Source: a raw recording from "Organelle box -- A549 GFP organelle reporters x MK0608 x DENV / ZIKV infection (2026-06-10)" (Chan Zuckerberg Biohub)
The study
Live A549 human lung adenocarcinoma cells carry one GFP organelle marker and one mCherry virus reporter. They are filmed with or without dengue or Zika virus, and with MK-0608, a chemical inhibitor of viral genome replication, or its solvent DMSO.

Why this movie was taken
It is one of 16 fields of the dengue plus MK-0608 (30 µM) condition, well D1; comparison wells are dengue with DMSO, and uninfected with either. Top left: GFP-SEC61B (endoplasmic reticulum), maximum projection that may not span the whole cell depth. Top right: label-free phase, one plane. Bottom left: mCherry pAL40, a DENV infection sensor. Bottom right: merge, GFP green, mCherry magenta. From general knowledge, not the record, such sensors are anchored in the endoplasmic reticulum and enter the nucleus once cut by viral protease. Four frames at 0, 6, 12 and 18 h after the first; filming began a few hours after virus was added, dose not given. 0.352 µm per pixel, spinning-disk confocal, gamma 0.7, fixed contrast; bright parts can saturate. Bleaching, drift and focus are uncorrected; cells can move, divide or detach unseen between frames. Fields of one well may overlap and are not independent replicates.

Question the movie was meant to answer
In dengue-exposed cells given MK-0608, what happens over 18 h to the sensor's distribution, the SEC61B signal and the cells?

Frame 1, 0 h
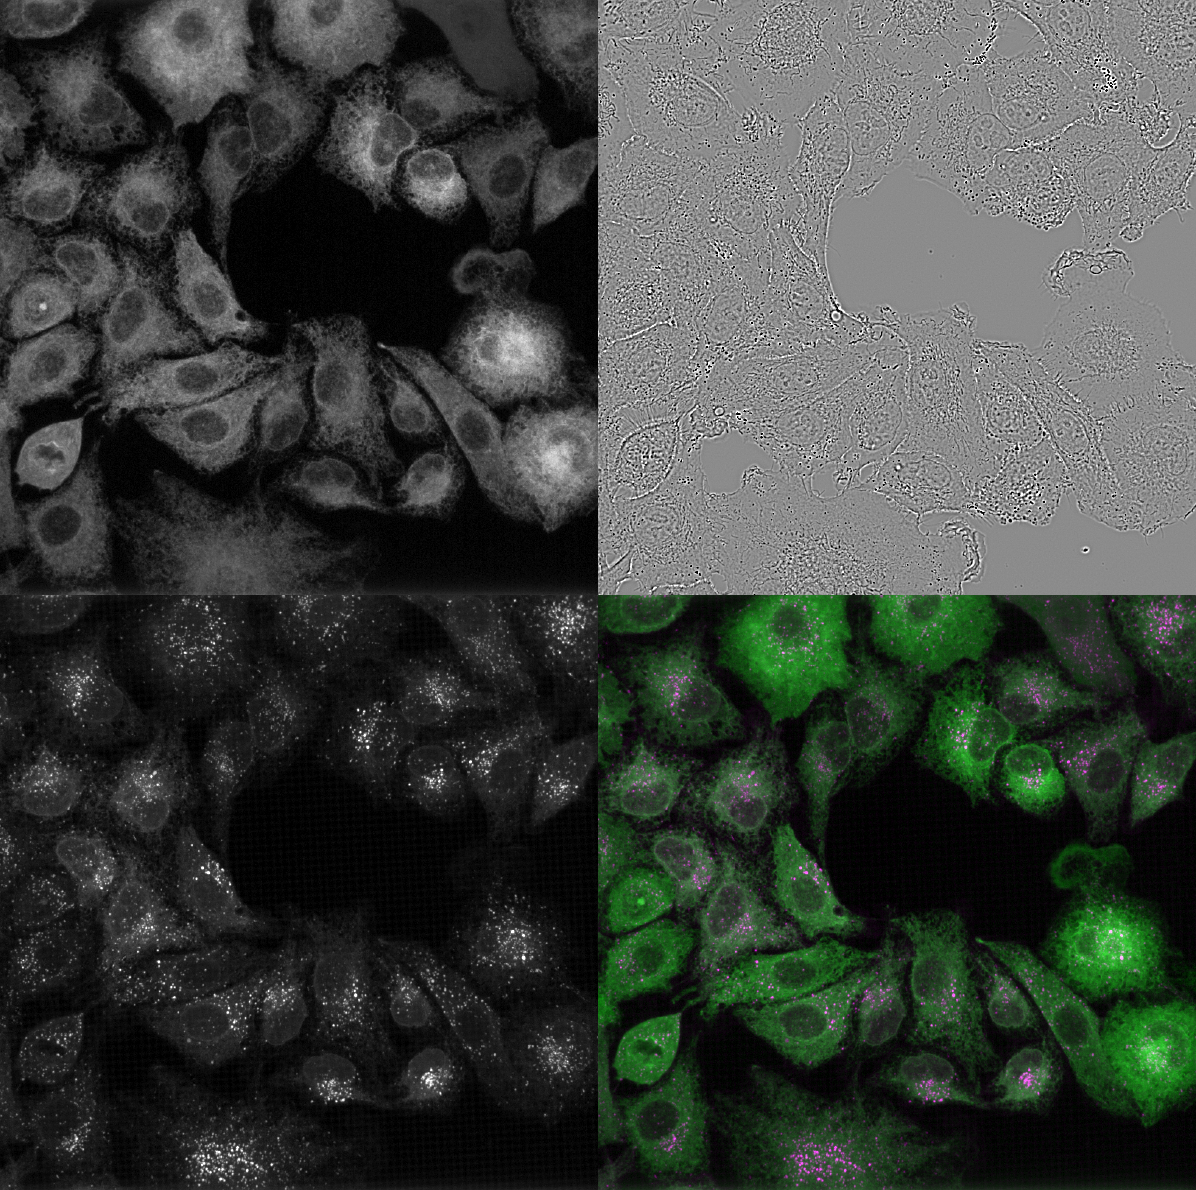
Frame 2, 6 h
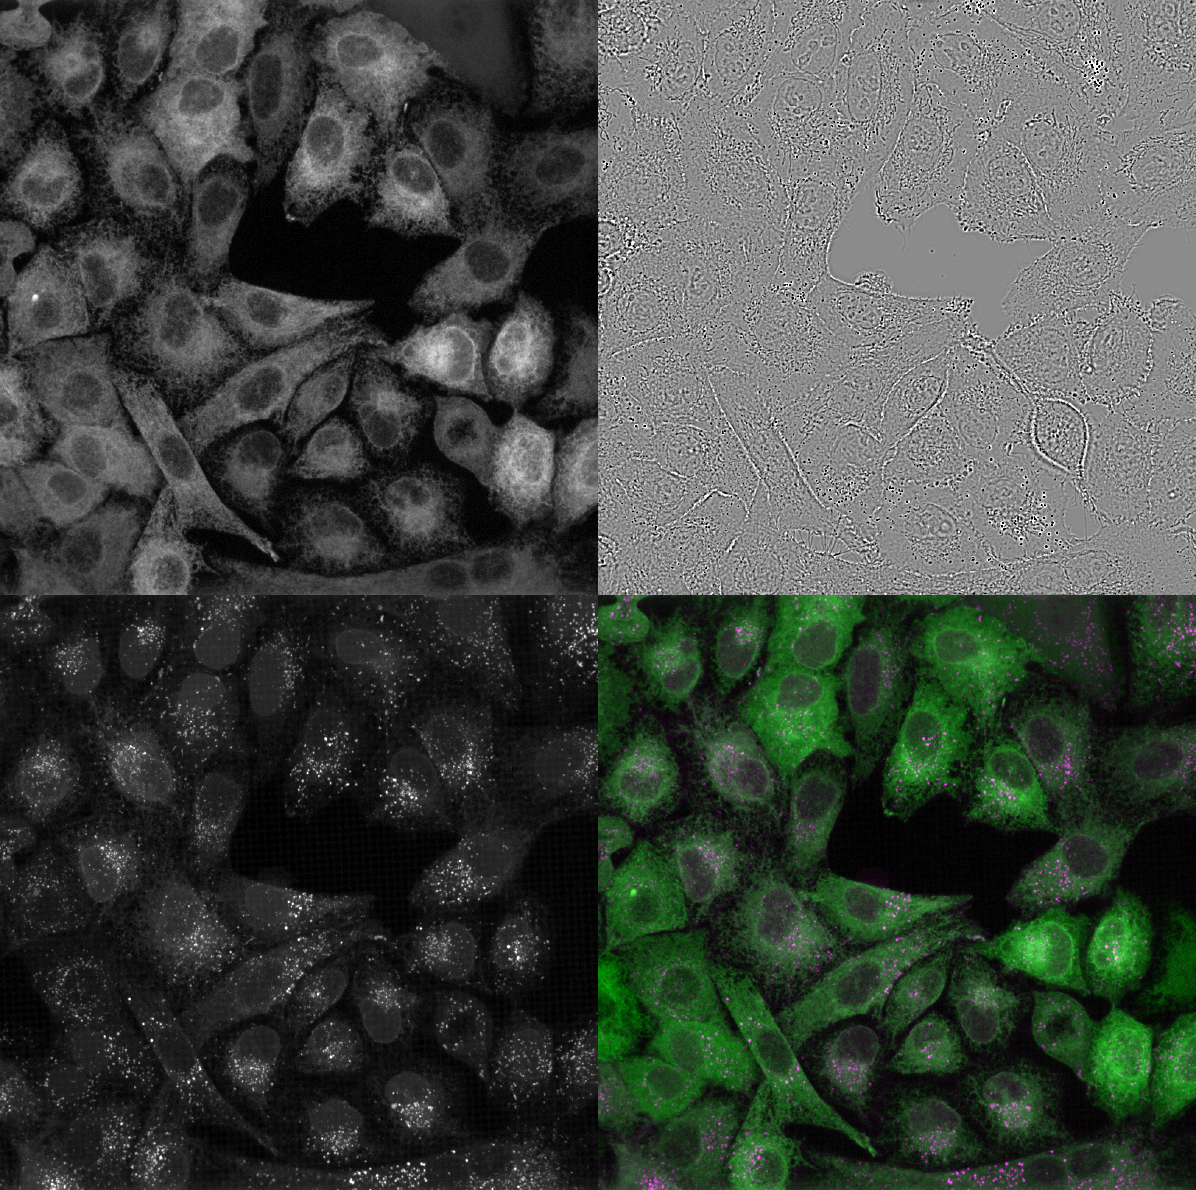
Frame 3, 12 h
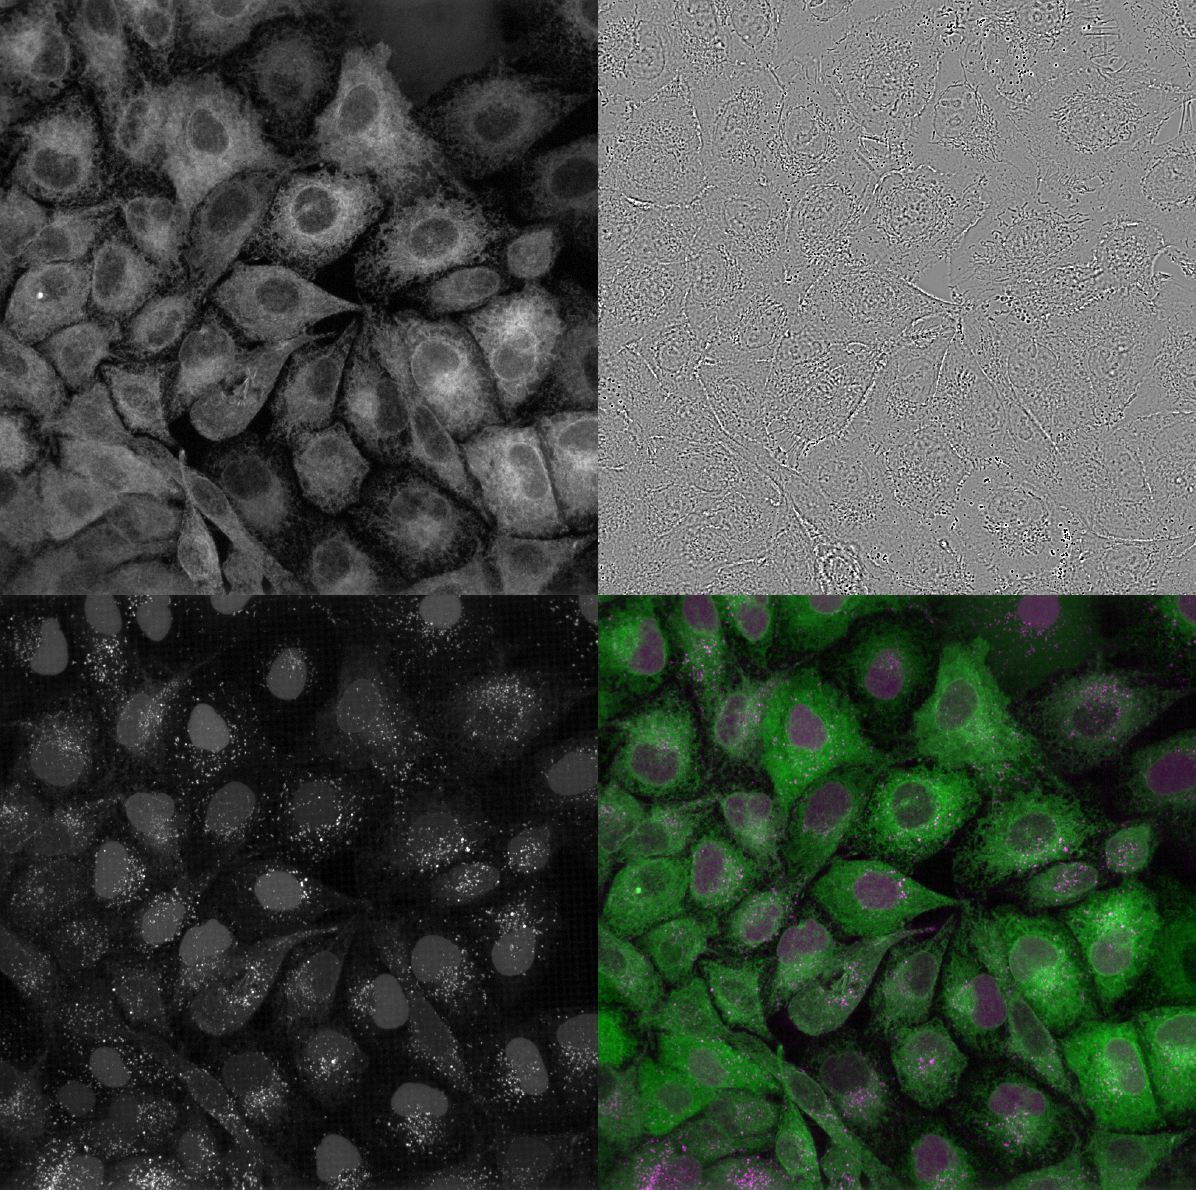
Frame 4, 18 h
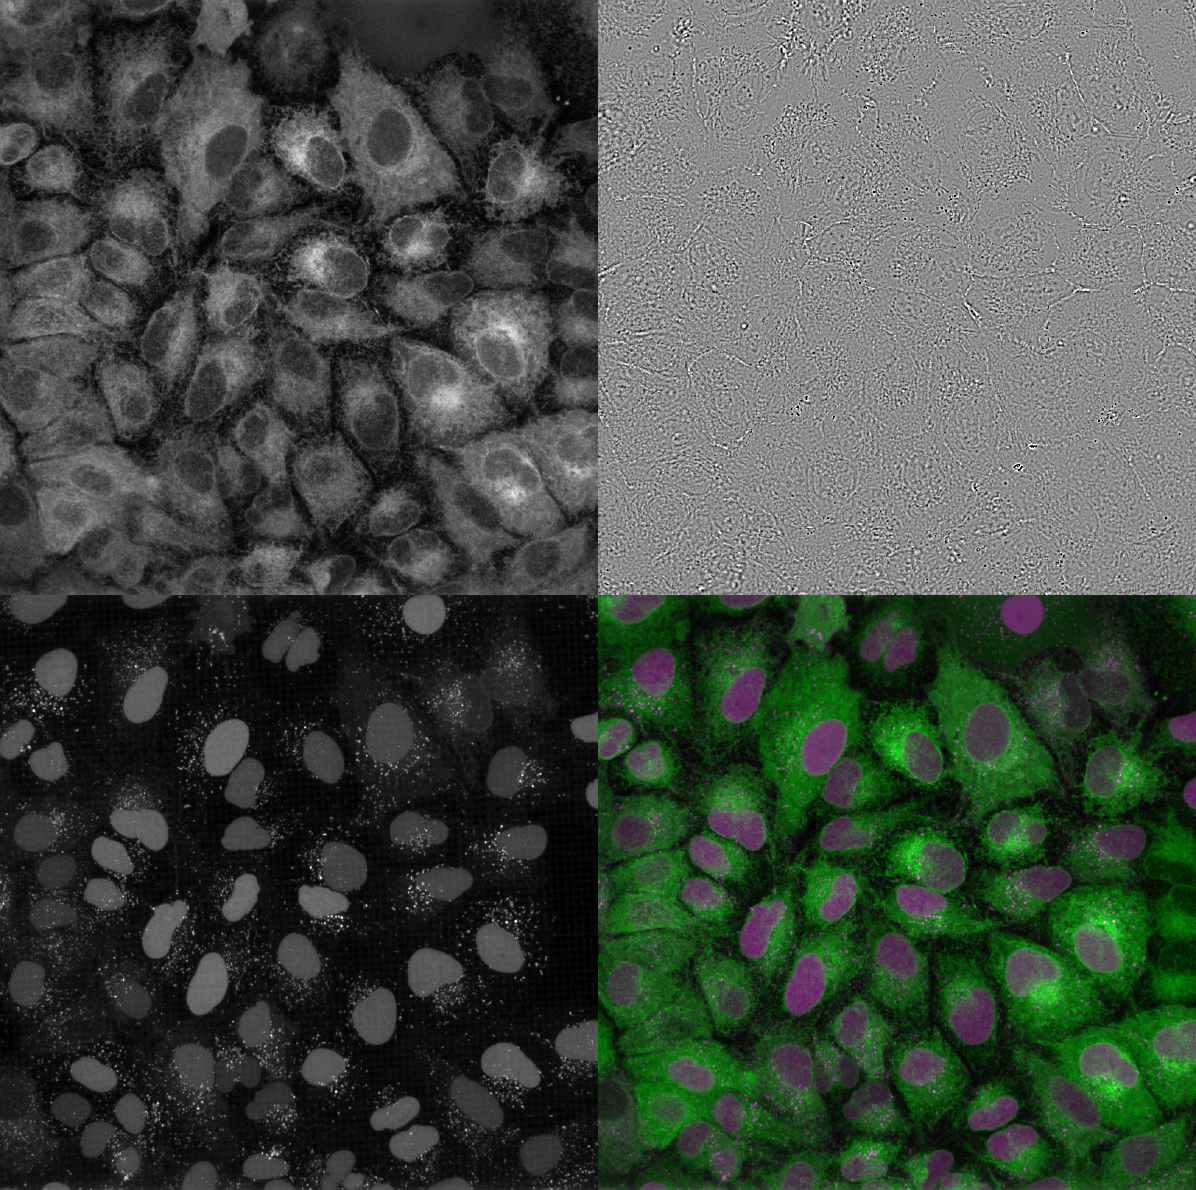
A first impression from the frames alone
Protease sensor is cleaved in nearly all cells under MK-0608 while the ER stays a spread network. The frames show nuclear mCherry going from little at 0 h to most nuclei at 18 h. SEC61B gains at most modest density beside nuclei. According to the earlier notes, infected DMSO cells with similarly bright nuclei already carry compact bright ER masses at 12 h, and uninfected cells do not fill. Inference: catalytic cleavage needs little protease, whereas gathering the ER may need abundant viral membrane proteins or RNA replication. The inhibitor would then separate two steps that normally run together. Remodelling could also simply lag, or inhibition could be incomplete.

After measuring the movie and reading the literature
Dengue sensor fires before the ER clumps
In one well of dengue-exposed lung cells given a viral replication blocker, most nuclei (82 of 97 marked, in two fields) lit up with the infection sensor by 18 h while the endoplasmic reticulum was mostly still spread out, a state that untreated infected cells also show at 6 h, before their ER gathers beside the nucleus.

Tests the claim needs but that could not be run: staining for viral protein and RNA, filming beyond 18 h, replicate wells, and tracking of single cells. The cause is therefore inferred.

The observation is real. With MK-0608, nuclei are mostly dark at 0 and 6 h (by eye). By 18 h, 52 of 56 marked nuclei are filled in the main field and 30 of 41 in a second field of the same well. No uninfected nucleus passes the same cut (0 of 53). 'Nearly all' describes the main field only. SEC61B around filled nuclei stays spread, at a peak-to-median ratio of 2.1-2.2, whereas infected DMSO cells reach 3.4-3.5 at 12 h and 3.7-4.0 at 18 h. A segmentation-free measure agrees.

The first reader asked for a match on nuclear signal. In that match 8 of 31 drug-treated cells, but 42 of 59 DMSO cells at 12 h, exceed a ratio of 2.8. The separation survives, unevenly: in the second drug field it is 4 of 8, and one of four field pairs misses significance (p 0.051). Cells share wells, so the small p values overstate certainty.

The claim that the two steps 'normally run together' fails. In DMSO cells at 6 h, 62 of 74 nuclei are already filled while the ER is still mostly spread. Cleavage comes first in ordinary infection. Matched by nuclear mCherry, those cells cannot be told from drug-treated cells at 18 h (p 0.8-0.95).

Is it only delay? The tests disagree. Ranking cells by likely time since filling gives 2.19 (n=24) with drug and 3.09 (n=42) in DMSO, and three of four field pairs agree. Among cells whose sensor is most cleared from around the nucleus, DMSO cells at 6 h are already more compact (3.10, n=9) than drug-treated cells (2.24, n=29; p 0.016). Other clearance bins show no clear difference. Slower and lower build-up of viral protein would account for most of this; that is inference.

The projection flattens cell depth but is the same in every well, and uninfected cells with and without drug do not differ (1.73 each). One well per condition leaves well effects open.

A dual reporter has shown nuclear entry with rising ER signal in dengue infection (PMC9640912). Flavivirus proteins remodel ER without RNA replication (PMC6714791, PMC10754076), against an absolute RNA requirement. EC50 values of 5-15 uM make partial block at 30 uM plausible. What is left as new is a drug-held state with the sensor cut and the ER spread: useful, and largely expected.

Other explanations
1. Pure lag of about 12 h, about 0.15. For: matched by nuclear mCherry, drug 18 h equals DMSO 6 h; D1_2 has 4 of 8 matched cells already >2.8. Against: rank match for time since filling, 2.19 (n=24) vs 3.09 (n=42), p 7e-4; by field pair p 0.015, 0.035, 0.0009 and 0.2. Matched by nucleus/ring mCherry 8-14, drug 2.30 (14) vs DMSO 6 h 3.11 (8), p 0.04, but 5-8 gives no difference from DMSO 6 h (p 0.56) or DMSO 12 h (p 0.54). Small samples, many comparisons, no tracking.
2. Gathering requires RNA replication itself, about 0.1. For: low ratio even in the brightest nuclei (n=7, 2.22). Against: published viral NS proteins remodel ER without RNA replication (PMC6714791, PMC10754076).
3. Direct drug effect on ER, <0.05. Uninfected drug vs DMSO 1.73 (13) vs 1.73 (20), p 0.52 at 18 h. An effect seen only on virus-induced gathering is not excluded.
4. Well-to-well difference in dose or cells, about 0.05 as the sole cause: cannot be excluded with one well each.
5. Focus, bleaching, saturation or projection artefact, <0.05. Contrast is fixed and values linearised. The projection could hide vertical stacking or thin-layer differences and could inflate brightness in thick or rounded cells, but it applies equally to all wells and uninfected fields stay flat.
6. Sensor leak without protease: not seen in 0 of 53 uninfected nuclei.

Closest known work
Nearest: PMC9640912 (opened), FlavER, ER-anchored NLS reporter plus ER marker in live DENV-infected U2OS cells. Same: nuclear entry from about 8 hpi, half-maximum about 14 hpi, rising perinuclear ER signal. Differs: strong positive correlation of the two reported; a word search for replication-inhibitor names (NITD, 7DMA, MK-0608) found no use of one. Left as new: the drug-held, sensor-cut, ER-spread state and the 6 h order in A549.
PMC10754076 (opened): flaviviruses gather ER into perinuclear compartments in step with viral RNA from 16 hpi (ZIKV); NS1-5 or NS1-4B suffices; bortezomib hinders it. No protease sensor in passages read.
PMC6714791 (opened): TBEV NS1-NS4B dilates ER without viral RNA replication. No infection drug test in passages read.
PMC4862633 (opened): 7DMA (MK-0608) blocks ZIKV RNA synthesis; EC50 5-15 uM quoted for several flaviviruses. No ER readout in passages read.
Abstract only: PMC5697845, PMC6508626, PMC8041242.

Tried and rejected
Automatic detection of unfilled nuclei: incomplete, so fractions use hand marks, which were placed unblinded. Single-cell tracking: not run; 6 h steps with division and movement. Rank match used instead and assumes brightest nuclei filled first. Nuclear mCherry as a gauge of viral load: rejected. Nucleus/ring >8: drug 18 h 2.24 (n=29) vs DMSO 6 h 3.10 (n=9), p 0.016; this contradicts the equality seen when matching by nuclear mCherry, so that equality depends on the matching variable. Lower clearance bin 2-5: 1.85 (18) vs 2.14 (22), p 0.09. Looser filling cut 1.5 dropped as unspecific. Not testable here: viral protein, RNA, later times, replicate wells.

